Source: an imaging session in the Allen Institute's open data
# Vision pulls two groups of inhibitory cells apart, and brain state lifts both

When an expected picture fails to appear, many inhibitory neurons near the surface of mouse visual cortex grow more active. It is tempting to call this surprise. In this mouse, the same cells rose just as high for about six seconds of a continuous film, in which nothing was left out. In both cases, a second and deeper group of inhibitory cells fell. Once, in front of a blank screen, the upper cells surged for nearly two minutes, and part of the deeper group fell then too.

The response to a missing picture thus looks like one tilt of a standing see-saw between two kinds of inhibition. A trace of that see-saw was present before the first picture of the day. Meanwhile a slow state, probably tied to running, raised and lowered both ends together, and in most cells it mattered more than the task pictures did. Because the mouse gave up its task after twenty minutes, the session also shows that this high-activity state is something other than engagement.

## The circuit and the experiment

Cortical inhibition comes from several families of cells. Parvalbumin (PV) cells inhibit the bodies of excitatory neurons, and somatostatin (SST) cells inhibit their dendrites. Cells that make vasoactive intestinal peptide (VIP) mainly inhibit SST cells, which inhibit them in return. Layer 1 has further types, including neurogliaform cells.

Here all of them carried the calcium indicator jGCaMP8s, in one adult female mouse. A two-photon microscope followed 828 cell bodies in a 400 µm wide column of primary visual cortex. It sampled eight depths from 44 to 333 µm, roughly layer 1 to the top of layer 4, 9.5 times a second. Activity is given as ΔF/F, the fractional rise in a cell's fluorescence. The cells' families were not identified, so any family name attached to them below is a guess.

For an hour, one of eight natural pictures flashed for 0.25 s every 0.75 s, with grey in between. The mouse's job was to lick for water when the picture changed, which happened 308 times. On 170 occasions a flash was omitted. At this stage of the protocol a trained mouse normally meets a new set of pictures, although this animal's earlier exposure could not be checked. Five minutes of grey preceded the task and five followed it. A 30 s film then played ten times. Licks were available, but running speed and pupil size were not.

## 1. Upper cells fill the gaps, and deeper cells follow the pictures

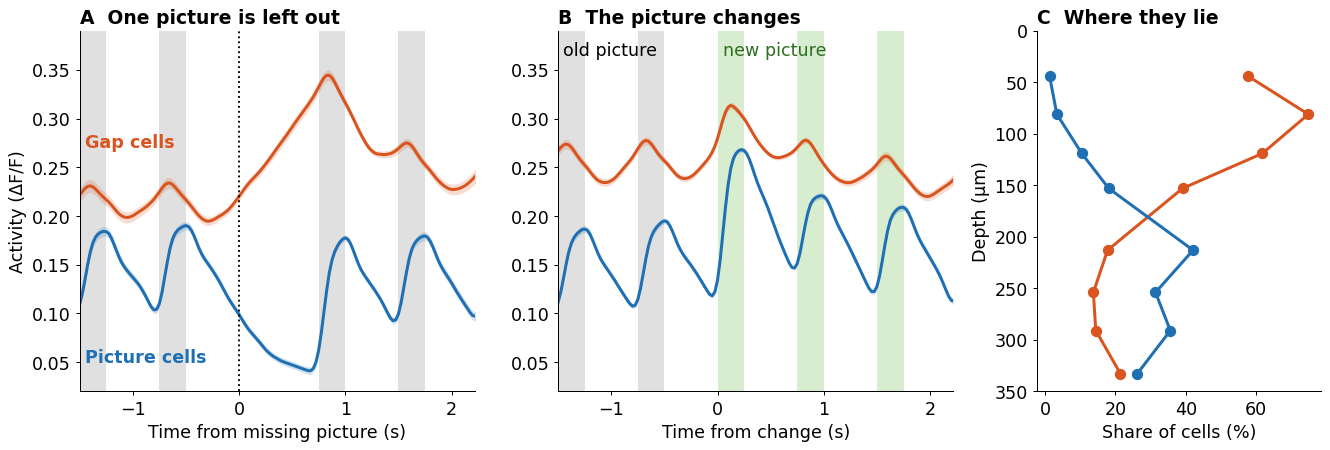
An omission raised activity in 314 cells (38%), by 0.10 ΔF/F on average. I call these gap cells. It lowered activity in 177 cells (21%), by 0.08. These picture cells rose within a tenth of a second of each flash and sank when none came. The other 337 cells lay in between, and most of them answered flashes more weakly. The two groups are the ends of a continuum, but a cell's place on it was stable: alternate omissions gave nearly the same values (correlation r = 0.94).

The balance reversed with depth (panel C). From 44 to 119 µm, 66% of cells were gap cells and 5% were picture cells. From 213 µm down, the shares were 17% and 34%. The crossover lay between 153 and 213 µm, within layer 2/3. Stray light from the surrounding mesh of fibres does not explain the split, since nearly every cell kept its sign whether that light was ignored or subtracted in full.

Picture cells were broadly tuned. The typical one answered seven of the eight pictures, though the best picture drove about three times the response of the worst. Their combined activity identified the picture on 71% of held-out flashes, against 42% for an equal number of gap cells and 12.5% by chance.

Gap cells did not wait for the omission (panel A; shaded bars are flashes). They began to climb about 0.2 s after every picture ended, and the next picture cut the climb short. When that picture was missing, they kept going. The climb steepened modestly, from 0.10 to 0.15 ΔF/F per second, but showed no jump at the moment the picture was due.

Other work suggests identities. In this task, VIP cells ramp between familiar pictures and through omissions (eLife 2020, PMC7043888). My guess is that gap cells are VIP cells together with layer 1 types, and that picture cells are SST and PV cells pooling the output of many excitatory neighbours. Each flash would then suppress the upper group, which recovers during the grey.

One thing does not fit. That study found little omission activity in VIP cells when the pictures were novel. Here the ramp was present in the first ten minutes with a nominally new set (0.055 ΔF/F over 23 omissions, half its average size). Either these pictures were not new to this mouse, or the ramp in the wider inhibitory population does not need familiar pictures.

## 2. A film tilts the same see-saw with nothing omitted

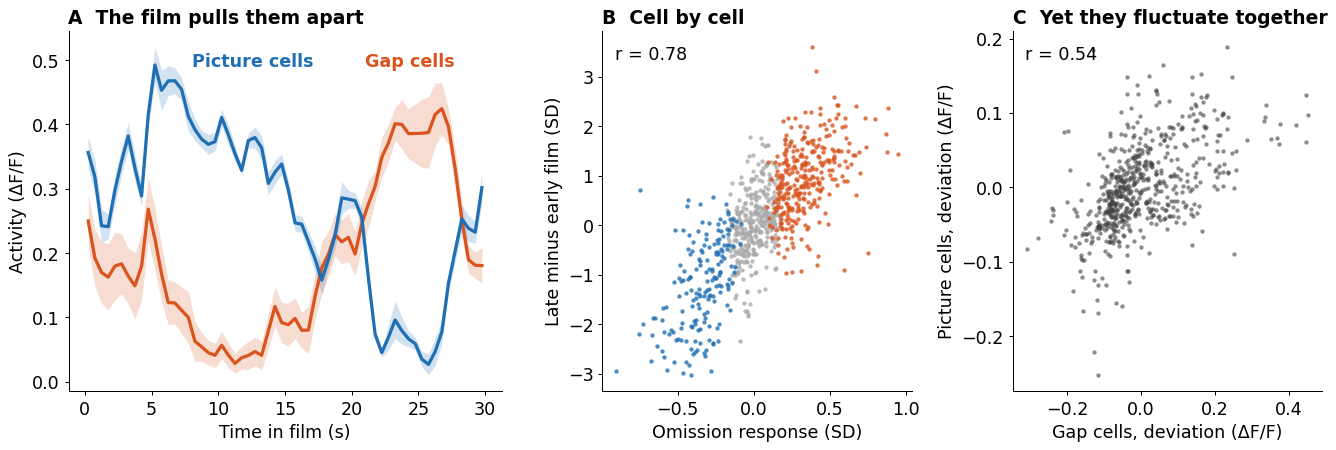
The film had no flashes, no omissions and no task, yet it sorted the cells in the same way. Between seconds 5 and 17, picture cells averaged 0.37 ΔF/F and gap cells 0.08. Between seconds 22 and 28 they traded places, at 0.08 and 0.39. That is as high as the top of the average omission ramp, about 0.34. Picture cells fell on all ten showings. Gap cells rose clearly on nine and stayed level on the last.

Across all 828 cells, the response to an omission predicted the preference for the late over the early stretch of film, with r = 0.78 (panel B, in units of each cell's standard deviation). The relation held at every depth (0.63 to 0.79). It remained 0.64 after allowing for both depth and each cell's sensitivity to the slow state described below. Nine in ten gap cells preferred the late stretch, and nine in ten picture cells preferred the early one.

The opposition belonged to the stimulus. The two groups' average time courses were close to mirror images (r = −0.77, mostly from this one slow swing). But their departures from those averages on single showings went in the same direction (r = +0.54, panel C). When gap cells were unusually active, picture cells tended to be so too. Mutual inhibition alone would not produce that. The groups probably also share a strong input.

It is known that VIP cells prefer low contrast and are suppressed by high contrast, while SST cells prefer high contrast (eLife 2020, PMC7591255). I could not inspect the film, but I suspect that its late stretch gives this patch of cortex little to see. Gap cells would then report weak visual drive, and an omission would be one way of supplying it. This agrees with a report that such ramps, in higher visual and parietal areas, occur in naive mice and reflect relaxation from the last stimulus (Science Advances 2026, PMC13496207). A small predictive component is not excluded.

## 3. A changed picture briefly drives both groups

What came before a flash altered its effect (first figure, panel B). Allowing for the fading signal of the previous flash, picture cells answered a changed picture about 1.6 times as strongly as a much-repeated one (0.19 against 0.12 ΔF/F). Most or all of that excess was gone by the second flash. Across the population, 494 cells (60%) responded reliably more to the change than to the flash before it, and none responded reliably less.

Rest did much less than change. After an omission had stretched the grey from 0.5 to 1.25 s, the old picture evoked only 1.1 to 1.3 times its usual response, depending on how the fading signal is treated.

In gap cells, history could briefly reverse the sign of the response. Over the first 0.3 s, compared with showing nothing, a repeated picture suppressed 123 of them and excited 15. A changed picture suppressed 47 and excited 90. The group's net excitation was small, and it was reliable only during the first twenty minutes. Over a full half second, even a changed picture suppressed more gap cells than it excited (94 against 52).

A likely mechanism is adaptation in the excitatory inputs that carry each picture. It would set in after one flash and outlast a one-second pause. A different picture recruits fresh inputs, which may be strong enough to outweigh the inhibition that gap cells receive. For a moment, both ends of the see-saw rise.

## 4. The population was most active after the mouse gave up

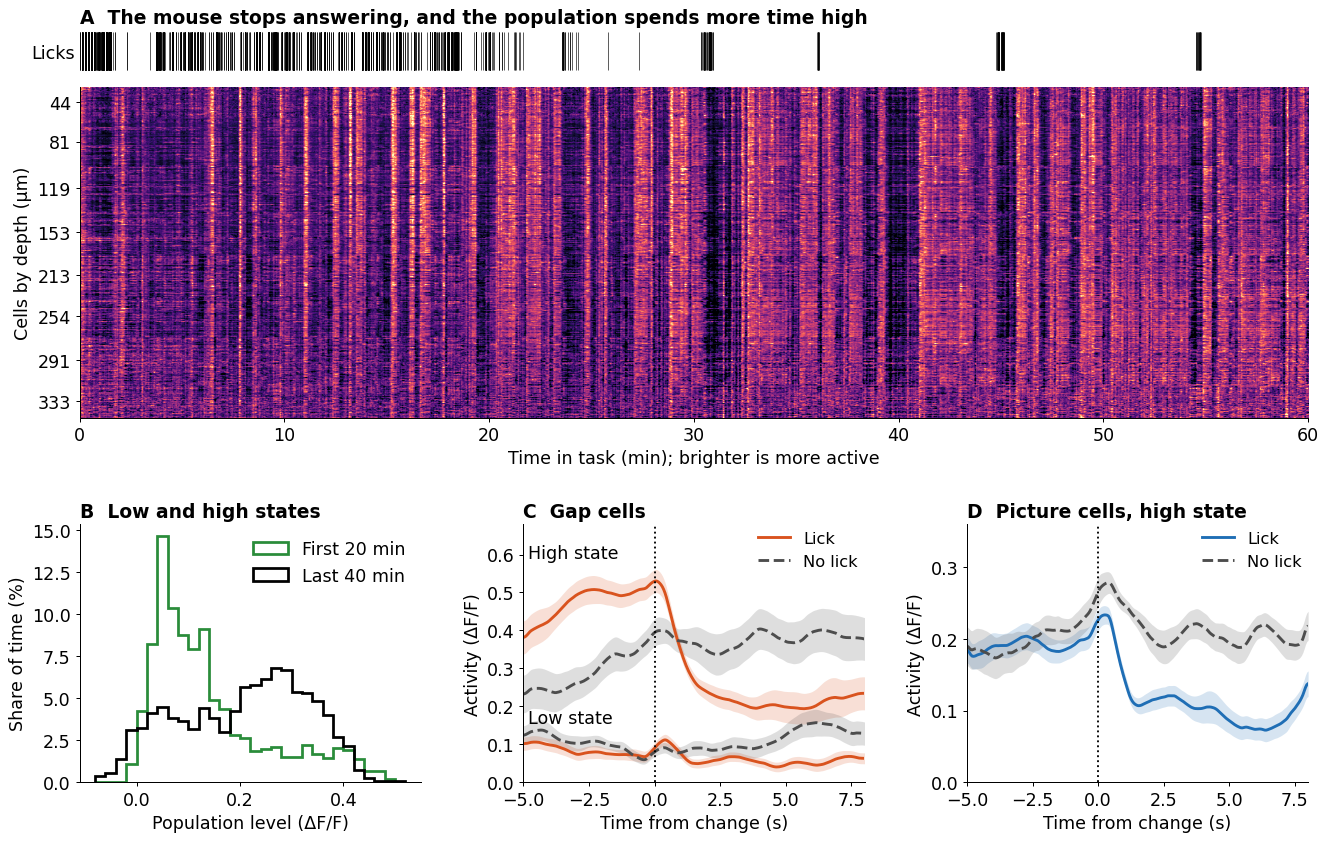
In the first twenty minutes or so, the mouse licked promptly after 48 of 80 changes (60%), with a median delay of 0.50 s. It licked after 12% of comparable unchanged flashes. For the rest of the hour it answered 2 of 228 changes.

Throughout, the population moved between a low and a high state, seen as dark and bright stripes running through the column (panel A). Fifty high episodes lasted more than 5 s, with a median of 23 s and a maximum of 160 s. About 700 cells (85%) were reliably more active in them. Gap cells went from 0.07 to 0.39 ΔF/F, and picture cells from 0.10 to 0.20. The share of cells lifted was 86–94% down to 254 µm, and only 48% in the deepest plane. Focus drifted under 3 µm in all eight planes, and quicker movements of the brain would hardly brighten so many cells at once.

The high state filled 24% of the working period and 60% of the time afterwards (panel B). Licking went with the low state: only 13% of the late, stray licks fell in high episodes. A correct lick during the high state was followed by a sharp drop. On all 18 such occasions gap cells fell, on average from 0.50 to 0.22 within about two seconds, whereas after missed changes they stayed high (panel C). Picture cells fell just as promptly, from 0.19 to 0.11 (panel D). In the low state, a lick made little immediate difference. If gap cells include VIP cells, their fall is unexpected, because reward has been reported to activate most VIP cells across the cortex (eLife 2022, PMC9683790).

The high state did not measurably impair detection. While working, the mouse caught 18 of 31 changes in the high state and 30 of 49 in the low state. Nor did the visual signal fade when it quit. Picture cells kept about nine-tenths of their response to a change, and the population still identified the new picture on 93% of changes.

The high state also sharpened the division between the groups. The omission ramp nearly doubled (0.14 against 0.07 ΔF/F). The correlation between a typical gap cell and picture cell, over fluctuations of a few seconds, fell from 0.27 to 0.16. Late in the session, pictures could be identified better in the high state (86% of flashes against 75%), though early on there was no difference.

Running is the most likely explanation. It is known to raise VIP, SST and PV activity during visual stimulation (eLife 2016, PMC5030095), and mice in this task typically stop running to lick (PMC7043888). A mouse that stops to drink, and runs more once it loses interest, would produce much of this pattern. Without a running record, locomotion, arousal and reward cannot be separated. Whichever it is, strong inhibitory activity here did not mean that the mouse was doing the task.

## 5. Almost no cell ignores the screen, but most follow the state more

Only 14 cells showed no reliable response to flashes, picture identity, changes or omissions. All 14 followed the slow state, and 11 responded to the film. With a harsher subtraction of stray light, the number unresponsive in the task grew to 67, still only 8%. Cells too quiet to be seen would be missing from both counts.

Many of these responses were nevertheless small. In the median cell, the slow rise and fall of cells in other planes accounted for 28% of the variation in activity during the task. The whole sequence of pictures, changes and omissions accounted for 3–5%. For gap cells the figures were 46% and 2%. For picture cells they were nearly level, at 15% and 11%. The lingering calcium signal favours slow influences, however. With its decay removed, the state led only twofold in the median cell and sevenfold in gap cells, and picture cells followed the pictures more.

So during the task, a neuron inhibited by gap cells would hear mostly about the animal's state, with a small visual ripple on top, although the film moved gap cells as far as the state did. One inhibited by picture cells would hear about both. This probably reflects a different mix of inputs, with more long-range and neuromodulatory drive near the surface and more local visual excitation below.

## 6. The division shows with no stimulus at all

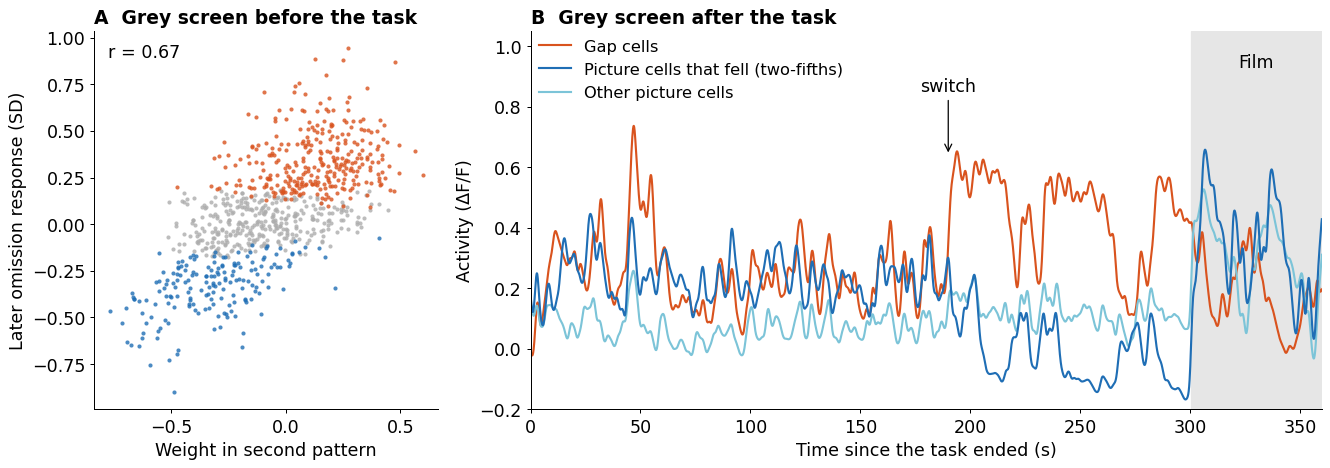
On the grey screen before the task, the strongest pattern of activity was again a common rise and fall. It carried 27% of the variance, and 95% of cells moved in the same direction. The second pattern, with 7%, set some cells against others, though too weakly to stop the two groups moving together overall (r = 0.45). A cell's weight in that pattern predicted how it would later respond to omissions (r = 0.67, panel A; 0.60 after allowing for depth) and to the film (r = 0.67).

Likewise, pairs of cells that fluctuated together on grey went on to respond alike to the film (r = 0.30 across pairs, against at most 0.07 when cells were shuffled within each depth). This held for pairs in different planes and more than 100 µm apart, so shared stray light is an unlikely cause. The day's pictures did not create the division. They acted on one that was already there.

The grey screen after the task gave the most striking display (panel B). For three minutes the groups wavered together. Then, at 190 s, with no lick and no change on the screen, gap cells jumped within about two seconds. They stayed high, with two interruptions, until the film began, averaging 0.45 ΔF/F against 0.25 before. That is close to their high state in the task, so the mouse may have begun to run.

In all, 283 cells rose and 142 fell by more than half their usual standard deviation. Among those that fell were 72 picture cells, two-fifths of the group, which dropped from 0.23 to about zero. The other picture cells rose slightly, from 0.07 to 0.12. The falling cells themselves dimmed while the fibres around most of them brightened, which argues against a general loss of signal. The film revived them at once.

These cells were not simply ones that shut down whenever gap cells are active. During the task, 72% of them were more active in the high state. My guess is that arousal both excites picture cells and, through gap cells, inhibits them. With pictures on the screen the excitation wins, and on grey the inhibition can. The effect of running on SST cells is known to depend on visual conditions, but the published reversal was in darkness, and on grey most SST cells were excited (Neuron 2018, PMC5946730). The cells that fell may instead be PV or SST subtypes that favour quiet rest (Nature 2022, PMC9279161).

Two observations argue against simple, direct suppression. These picture cells dipped within a few seconds but rebounded, and reached their floor only about 15 s after the gap cells jumped, too late for fast synaptic inhibition alone. And an earlier, briefer surge of gap cells did not silence them. A slower modulator may be involved. This was a single episode, so it shows what the circuit can do, and not how often it does so.

## What this suggests

In this one column, much of inhibitory activity can be described by two quantities. One is a common level, set by the animal's state. The other is a balance between a mostly superficial group and a mostly deeper group, tipped by the pictures, by the film and, in part, from within. That description is measured. The cell families, the role of running and the connections behind it are inferred.

If the inference is right, removing a picture does not simply withdraw inhibition from the upper cortex. It hands inhibition over to different cells with different targets, which may leave excitatory neurons more sensitive to whatever faint thing comes next. Molecular identification of these same cells, together with a record of running, would test most of this account.

